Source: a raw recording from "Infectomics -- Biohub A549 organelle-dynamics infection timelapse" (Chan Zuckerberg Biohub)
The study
Live A549 human lung adenocarcinoma cells carrying fluorescent reporters are imaged over time in 3D by light-sheet fluorescence and label-free microscopy (Mantis). With this marker, the archive holds 30 fields of Zika virus infection at MOI 5 (five wells) and 6 uninfected control fields (one well).

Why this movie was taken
It is one field of a systematic collection on organelle dynamics during infection, not chosen for what it shows, and may be uneventful. This field is from the Zika condition. Left panel: fluorescence; green is G3BP1 (cytosolic; gathers in stress granules), magenta is pAL17, a viral infection reporter. From general knowledge, not the record, such flavivirus sensors are anchored in the endoplasmic reticulum and move into the nucleus once cut by the viral protease. Right panel: label-free phase of the same field, one plane. 55 frames, 30 min apart, 3 to 30 h after infection (the archive's 'hours post perturbation' taken as the first frame); 0.227 µm per pixel. Phase is missing in frame 36. Fluorescence is a projection that may not span the whole cell depth, at gamma 0.7 and fixed contrast; bright parts can saturate. Bleaching, drift and focus are uncorrected. Fields of one well can overlap.

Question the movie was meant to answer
How do the distributions of G3BP1 and the infection reporter, and the appearance of the cells, behave over time in a culture exposed to Zika virus?

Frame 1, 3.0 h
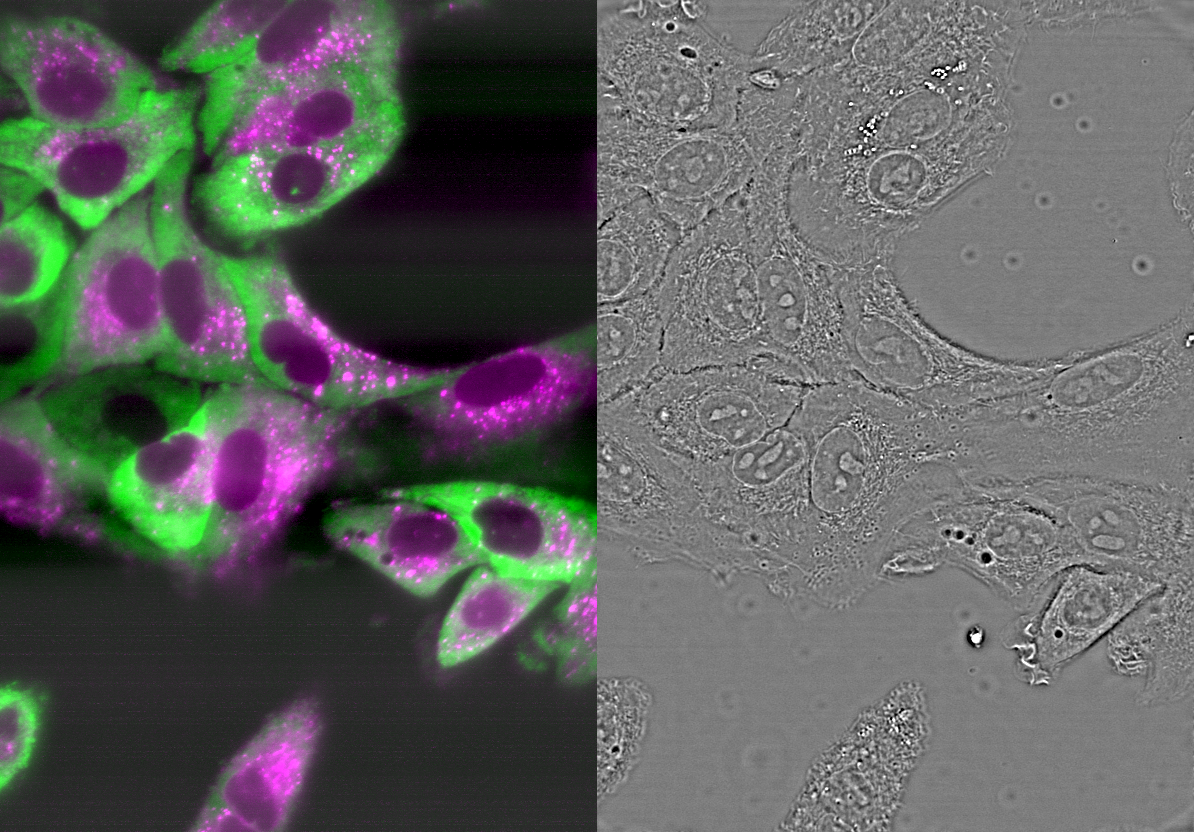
These A549 lung epithelial cells are still in an early, unstressed-looking state, with no clear sign that viral protease is active. G3BP1 is an RNA-binding protein that normally stays dispersed in the cytosol. When translation initiation stalls, for instance after PKR senses double-stranded RNA, it condenses with untranslated mRNA into stress granules. Zika replicates on ER membranes, where its NS2B-NS3 protease cuts the viral polyprotein. If pAL17 works like other flavivirus sensors, that protease would also free it from the ER to enter the nucleus. The experiment therefore asks when the protease becomes active in each cell, and whether G3BP1 condenses or stays dispersed.

At 3 h G3BP1 fills the cytoplasm smoothly and is largely excluded from nuclei, without convincing stress granules; its level differs greatly between neighbours, probably from uneven expression. pAL17 lies mostly around the nuclei as haze and bright puncta, which may be reporter clustered in ER or in lysosomes. Nuclei hold a weaker signal, a baseline against which to judge later entry, perhaps partly out-of-focus light. The cells are spread in a patchy layer with open edges, and phase shows intact nuclei with distinct nucleoli. Entry and first translation may be under way, but neither is visible here.

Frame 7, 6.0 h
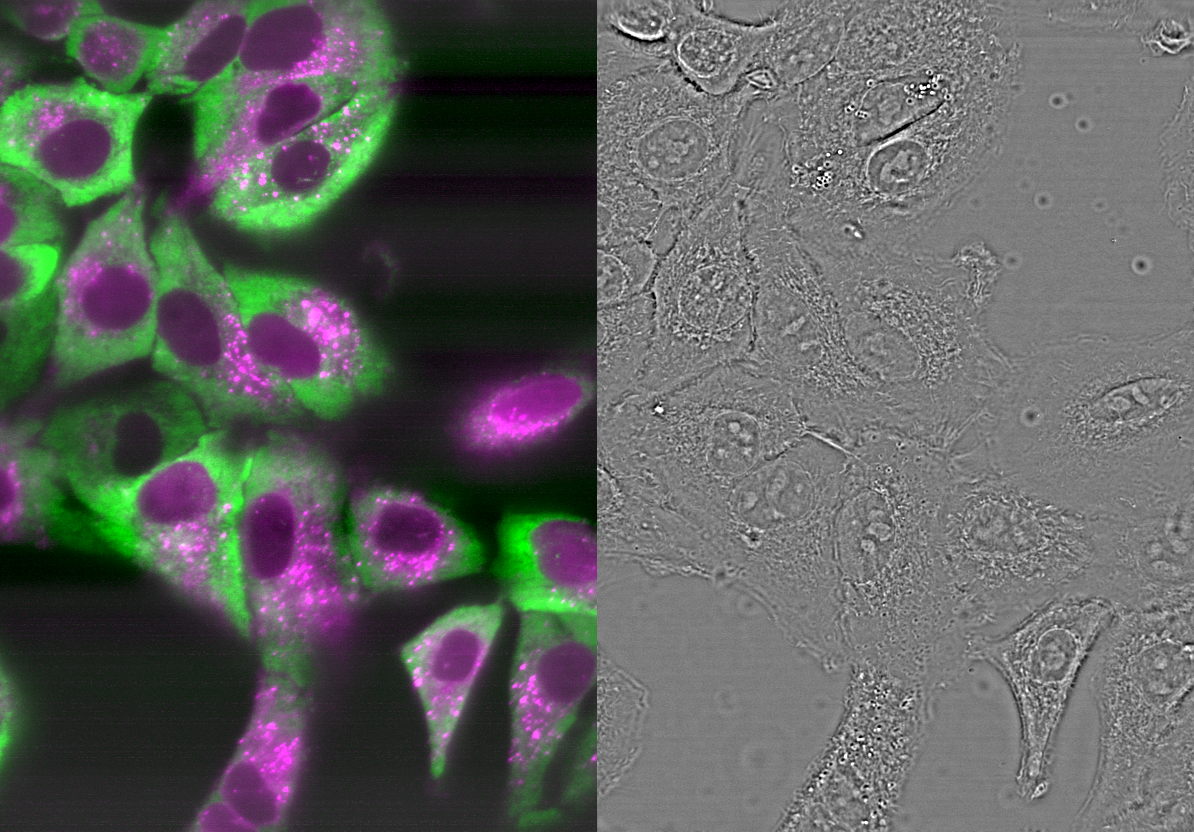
Over these three hours the A549 cells mainly migrate, rebuild their contacts and divide, and no infection response is yet convincing. The cell that bridged the gap withdraws its long process by about 4 h, then spreads a broad, G3BP1-filled edge. Below the cluster, the granular cell extends upward until it meets its neighbour at 6 h, and the small cell stretches into a tapered shape. At the upper-left edge a cell contracts without a nuclear outline at 5 h, is two rounded bodies at 5.5 h, and has begun to flatten by 6 h, so mitosis proceeds normally. These are ordinary activities of a sparse epithelial culture, suggesting that the cytoskeleton still works.

G3BP1 remains smooth in the cytoplasm, so there is no sign of the widespread translation arrest that would drive stress granules. In most cells pAL17 stays as perinuclear puncta around dimmer nuclei. The G3BP1-poor cell left isolated is the one to watch: its nuclear pAL17 nearly doubles between 4.5 and 6 h, which could be early cleavage. But the signal beside its nucleus brightens too, as the nucleus narrows, so a change in cell thickness or focus could explain both.

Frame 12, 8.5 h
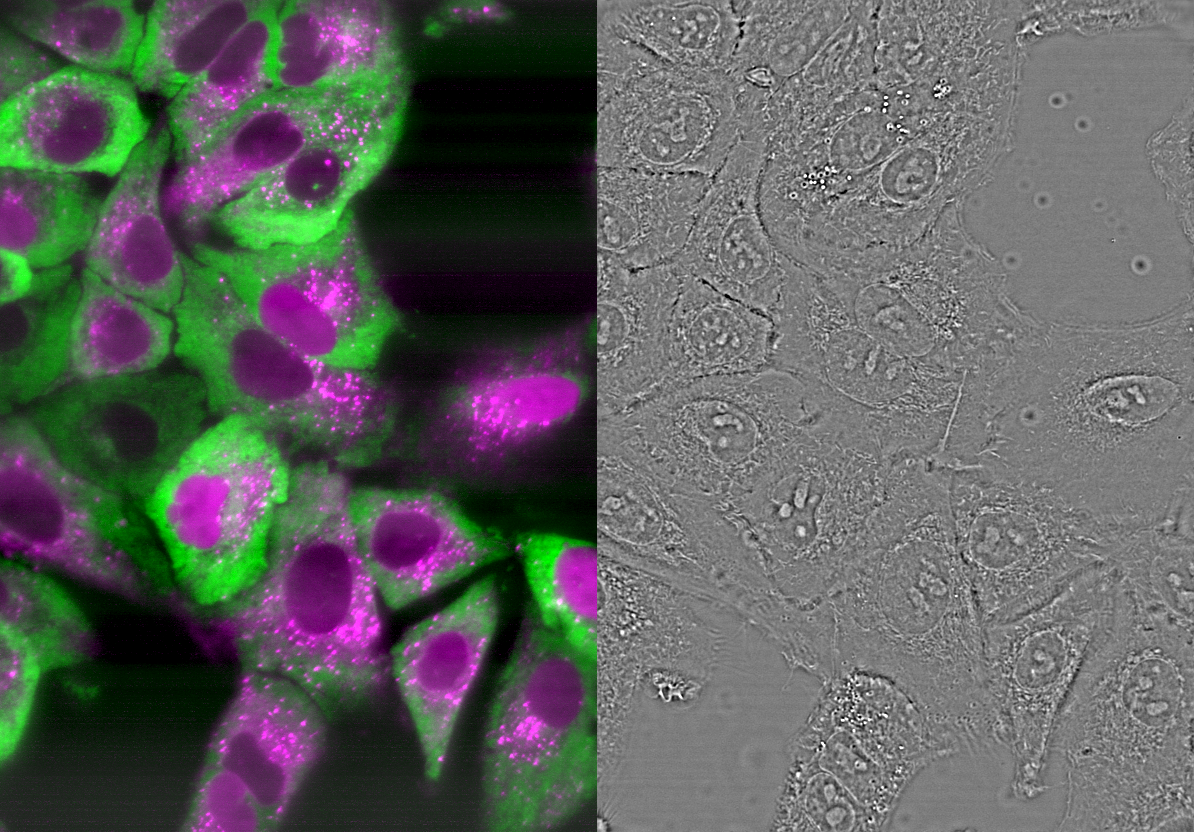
The first credible signs of viral protease activity appear in a few cells. In the strongly G3BP1-positive cell near the cluster's centre, nuclear pAL17 jumps by about half between 7 and 7.5 h and then stays high. That fits cleaved reporter entering the nucleus. But the cell also becomes compact and its nucleus lobed, so greater thickness could add to the signal. The cell that once bridged the gap follows more gently, its nuclear pAL17 rising by about two thirds since 6 h, while the nucleus pressed against it rises only slightly. The G3BP1-poor cell now has a nucleus brighter than its surrounding puncta, about three times its level at 4.5 h, which strengthens the case for cleavage there; phase shows its thin body meeting neighbours, so it was not isolated, as I had called it.

Elsewhere the culture still proliferates: one cell rounds up without a distinct nucleus at 6.5 h, is two daughters by 7 h, and both respread by 8.5 h. Their nuclear pAL17 shows no lasting rise. G3BP1 remains diffuse even in the candidate cells, so protease activity, if real, has not brought obvious stress granules.

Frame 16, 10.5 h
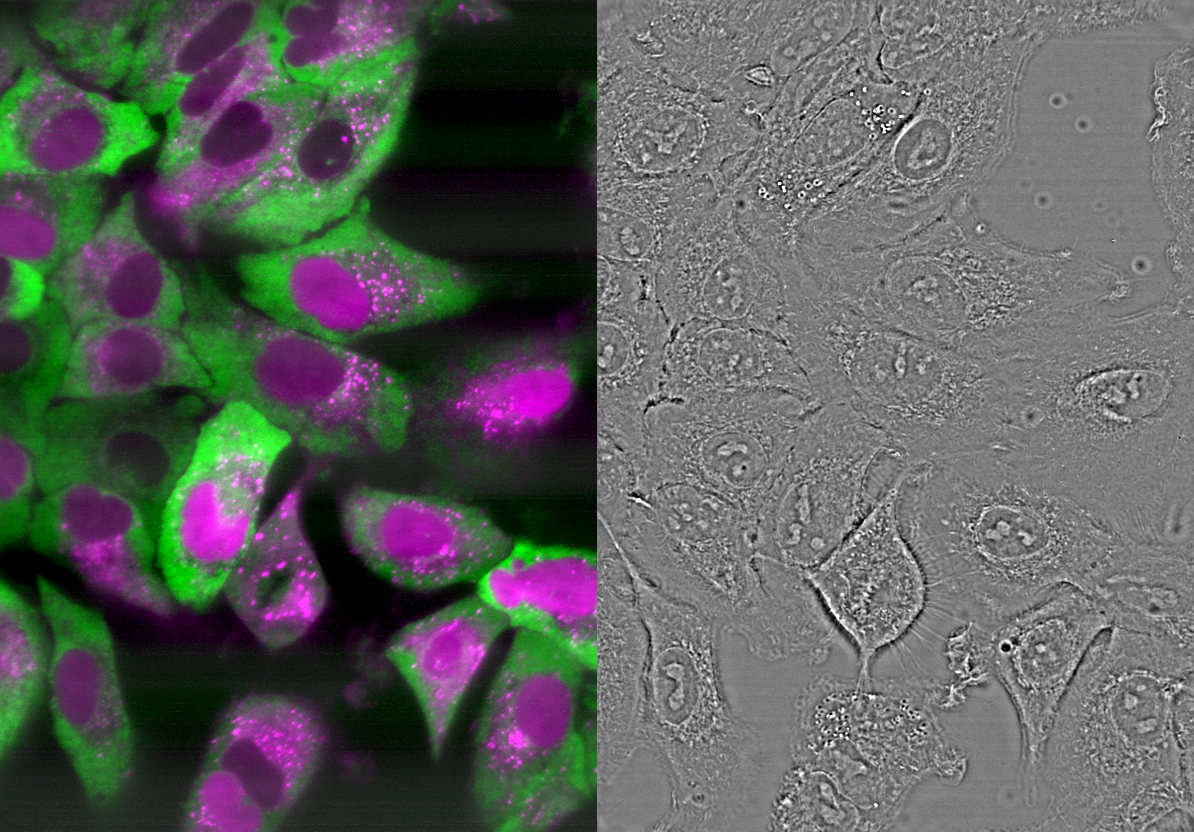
Reporter cleavage now looks likely in more A549 cells, while neighbours stay negative, as expected when infection advances unevenly from cell to cell. In the tapered cell beside the open gap, the former bridging cell, nuclear pAL17 has been climbing since about 6 h; it reaches roughly twice its 6 h level by 9.5 h and then holds. Its nucleus stays broad, so compaction explains this rise less easily than the one in the strongly G3BP1-positive cell, whose nucleus remains very bright. Nuclei in the upper cluster remain dark, arguing against a field-wide signal change.

G3BP1 stays smooth even in these cells, so translation is probably not stalled enough to build stress granules, or the virus blocks their assembly, as reported for Zika elsewhere [PMC6613768].

Cells still enter mitosis. The broad cell between the candidates collapses within 30 min into a teardrop trailing retraction fibres, its nuclear outline gone and pAL17 puncta gathered around a dark centre; this is probably mitotic entry rather than death. A cell at the opposite edge shows a blurred nuclear outline with patchy pAL17 inside at 9 h, contracts at 9.5 h, and has respread with a re-formed nucleus by 10 h, which fits a completed division with the sister cut off by the field edge.

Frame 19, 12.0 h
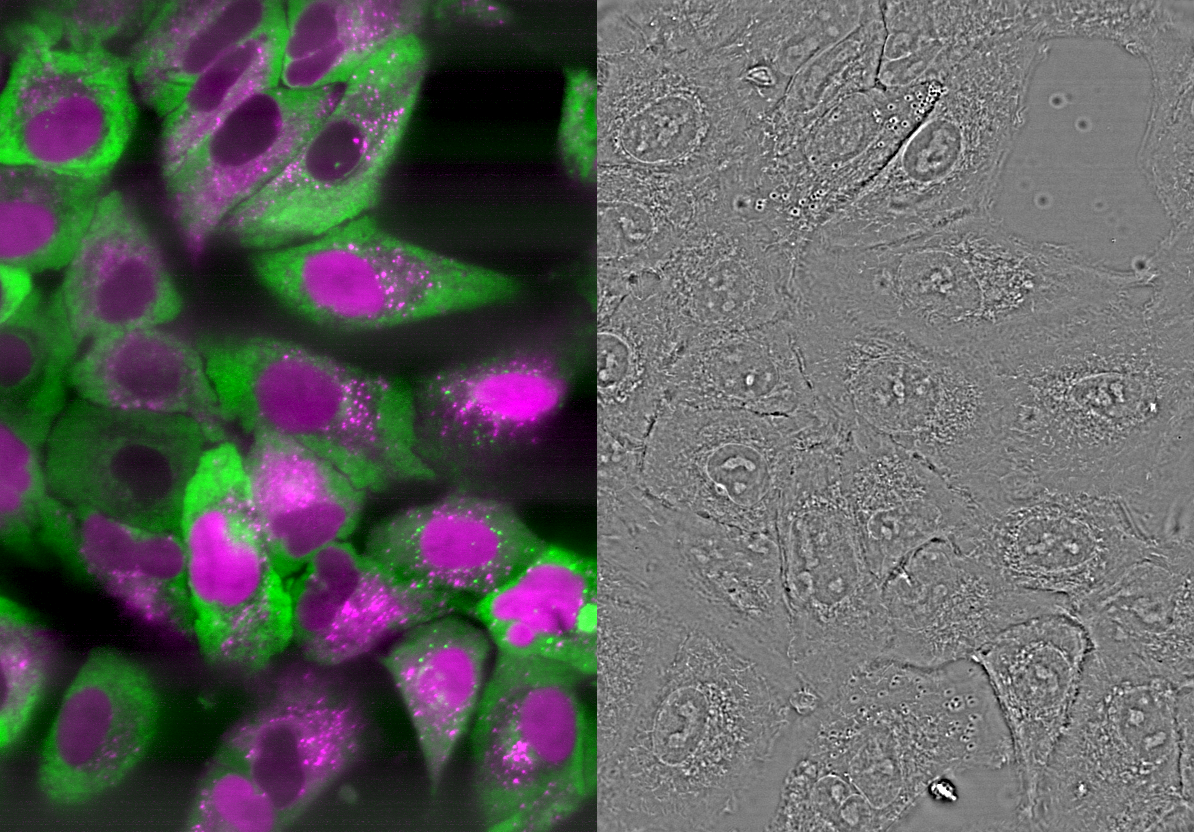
Some A549 cells now mount a stress-granule response, and it appears where reporter cleavage looks most likely. By 11 h, G3BP1 condenses into discrete cytoplasmic puncta in the oval cell right of the cluster and in the G3BP1-poor cell, both with bright nuclear pAL17. The triangular cell below follows, with clear puncta by 11.5 h as its nucleus brightens. Puncta persist to 12 h in all three, while pAL17-dark neighbours stay smooth. Viral RNA sensed by PKR, which then halts initiation through eIF2α, is a plausible cause, but neither is measured here.

My suggestion that Zika was blocking assembly therefore cannot hold for every cell. The strongly G3BP1-positive cell and the tapered cell still lack obvious granules despite bright nuclei, so cleavage and condensation are not tightly coupled. Stage of infection, or viral antagonism in those cells, could explain the difference.

The teardrop cell was indeed mitotic: two daughters are present by 11 h and spread afterwards, their nuclei still dim for pAL17.

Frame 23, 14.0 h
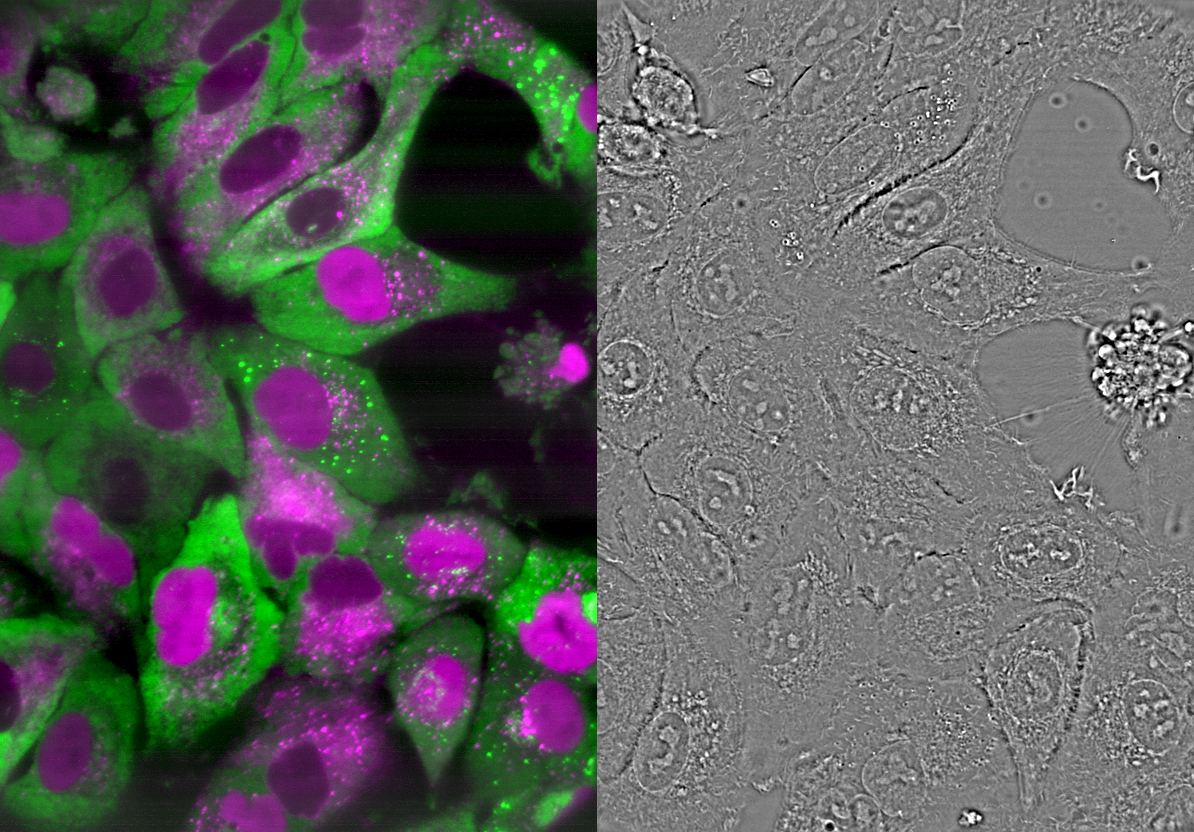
Infection-associated stress now probably ends in death for one A549 cell. From 12.5 h the G3BP1-poor cell, an early candidate for reporter cleavage, thickens around its nucleus as its granules become hard to see. Between 13.5 and 14 h it breaks into a cluster of blebs, pAL17 packs into one small mass, and retraction fibres mark its former footprint. This abrupt blebbing fits apoptosis, though caspases are not measured. The upper-left G3BP1-rich cell also contracts by 13.5 h, losing its nuclear outline; two rounded bodies at 14 h leave division or death open.

Stress granules appear in more cells. In the broad central cell they are faint at 13 h and distinct by 13.5 h, with only moderate nuclear pAL17. A left-edge cell forms them by 13 h although its nucleus stays dark, so cleavage and condensation are looser than I described. G3BP1 may condense there before cleavage is detectable. The oval cell shows fewer granules at 14 h, perhaps disassembly or focus. The tapered cell still lacks them.

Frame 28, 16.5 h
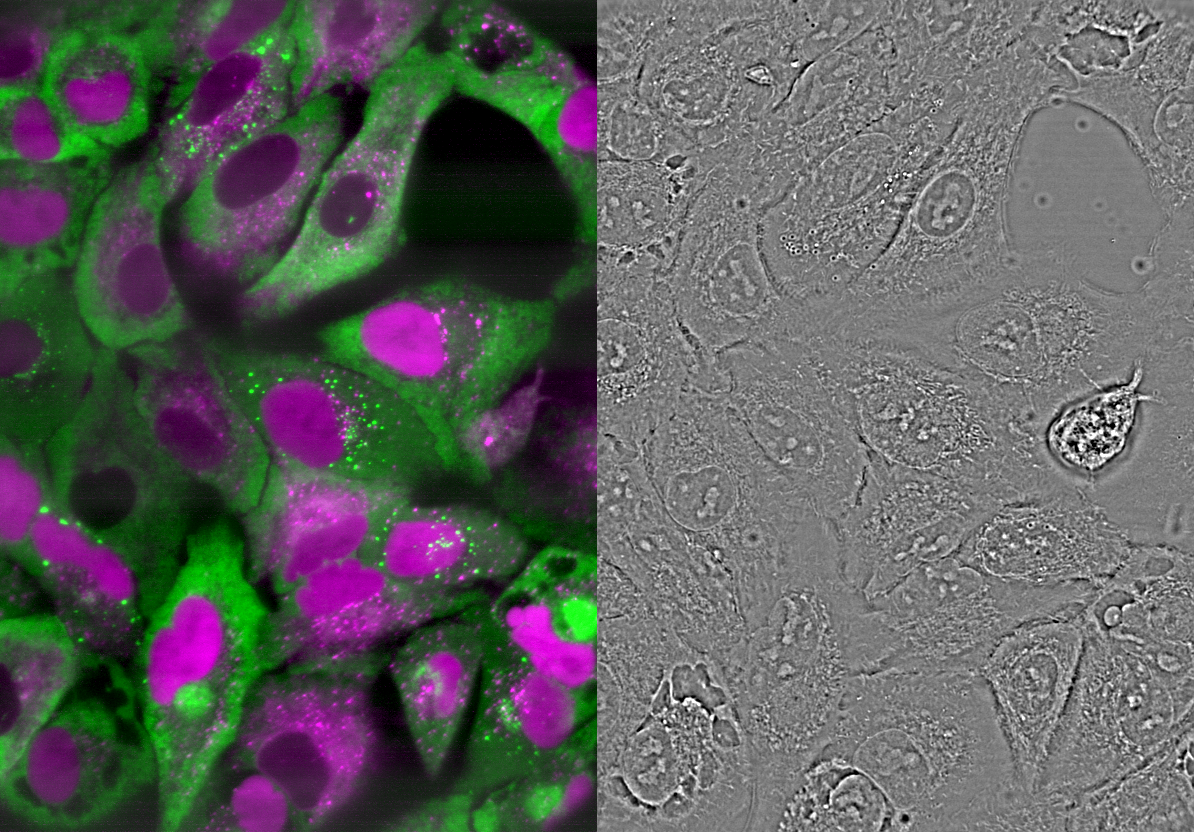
Infected-looking cells now reorganise their cytoplasm, and G3BP1 condensation proves to be brief in some of them. In the strongly G3BP1-positive cell, a hazy G3BP1 patch lying in the nuclear notch since about 12 h tightens into a compact round mass by 15 h; the right-edge cell carries a brighter one, also present since about 12 h. These masses differ from scattered stress granules and may be Zika replication compartments, since G3BP1 is found with Zika replication complexes elsewhere [PMC6613768], or simply aggregated G3BP1. By 16–16.5 h large vacuoles exclude G3BP1 in the right-edge and lower-left cells; Zika-driven ER or endosomal swelling is plausible.

Reporter cleavage probably spreads: the two central nuclei, previously dimmer than their perinuclear signal, brighten to exceed it. Granules persist in the broad central and oval cells. But the dim-nucleus cell beside the broad one fills with granules at 15 h and has lost them by 15.5 h, and the upper-right cell, packed with large granules at 14 h, loses nearly all of them within 30 min. Focus is an unlikely cause, because neighbouring granules stay sharp. Such pulses suggest that translation stalls and recovers quickly. Granules also appear at 16–16.5 h in the elongated left-hand cell with a lobed nucleus and in an upper-cluster cell whose nucleus remains dim.

The blebbed cell shrivels into a small remnant with fading pAL17, confirming death. The uncertain upper-left pair instead respreads as two daughters.

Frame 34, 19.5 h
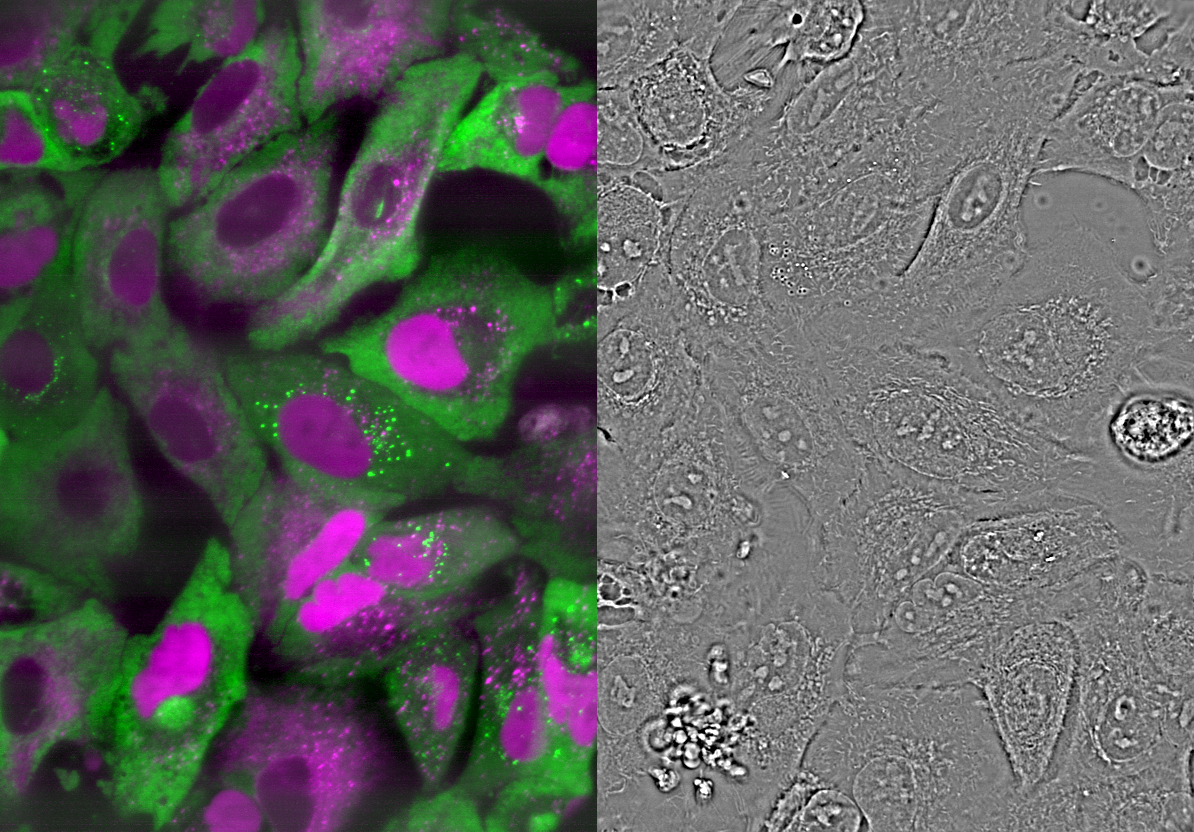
Cell death now becomes a recurrent outcome, and it takes cells that already looked infected. The elongated left-hand cell, with stress granules and a lobed, pAL17-positive nucleus, loses its granules by 17.5 h, shrinks at 18 h and blebs by 18.5 h. The lower-left cell shows G3BP1 puncta from 17 h as its large vacuoles collapse, nearly gone by 17.5 h, then breaks into blebs at 19 h. Vacuolation was therefore reversible there, not directly terminal. Apoptosis fits, though caspases are unmeasured.

A similar sequence may be starting in the upper-left cell, where peripheral vacuoles at 19 h give way to granules by 19.5 h. In two cells vacuole loss and G3BP1 condensation thus coincide, perhaps because one stress drives both. Granules are again brief elsewhere: the upper-cluster cell loses them by 17.5 h while its nucleus stays dim, and a dim-nucleus cell just left of that cluster gains many at 17.5 h and loses most by 18.5 h. Condensation can therefore be transient and need not end at once in death; the broad central cell keeps its granules.

The tapered cell still lacks granules and spreads into the gap. A G3BP1-poor zone bordered by pAL17 puncta indents its nucleus, probably reorganised ER or a replication compartment. The two central nuclei brighten further, although the upper one also narrows, which may concentrate its signal.

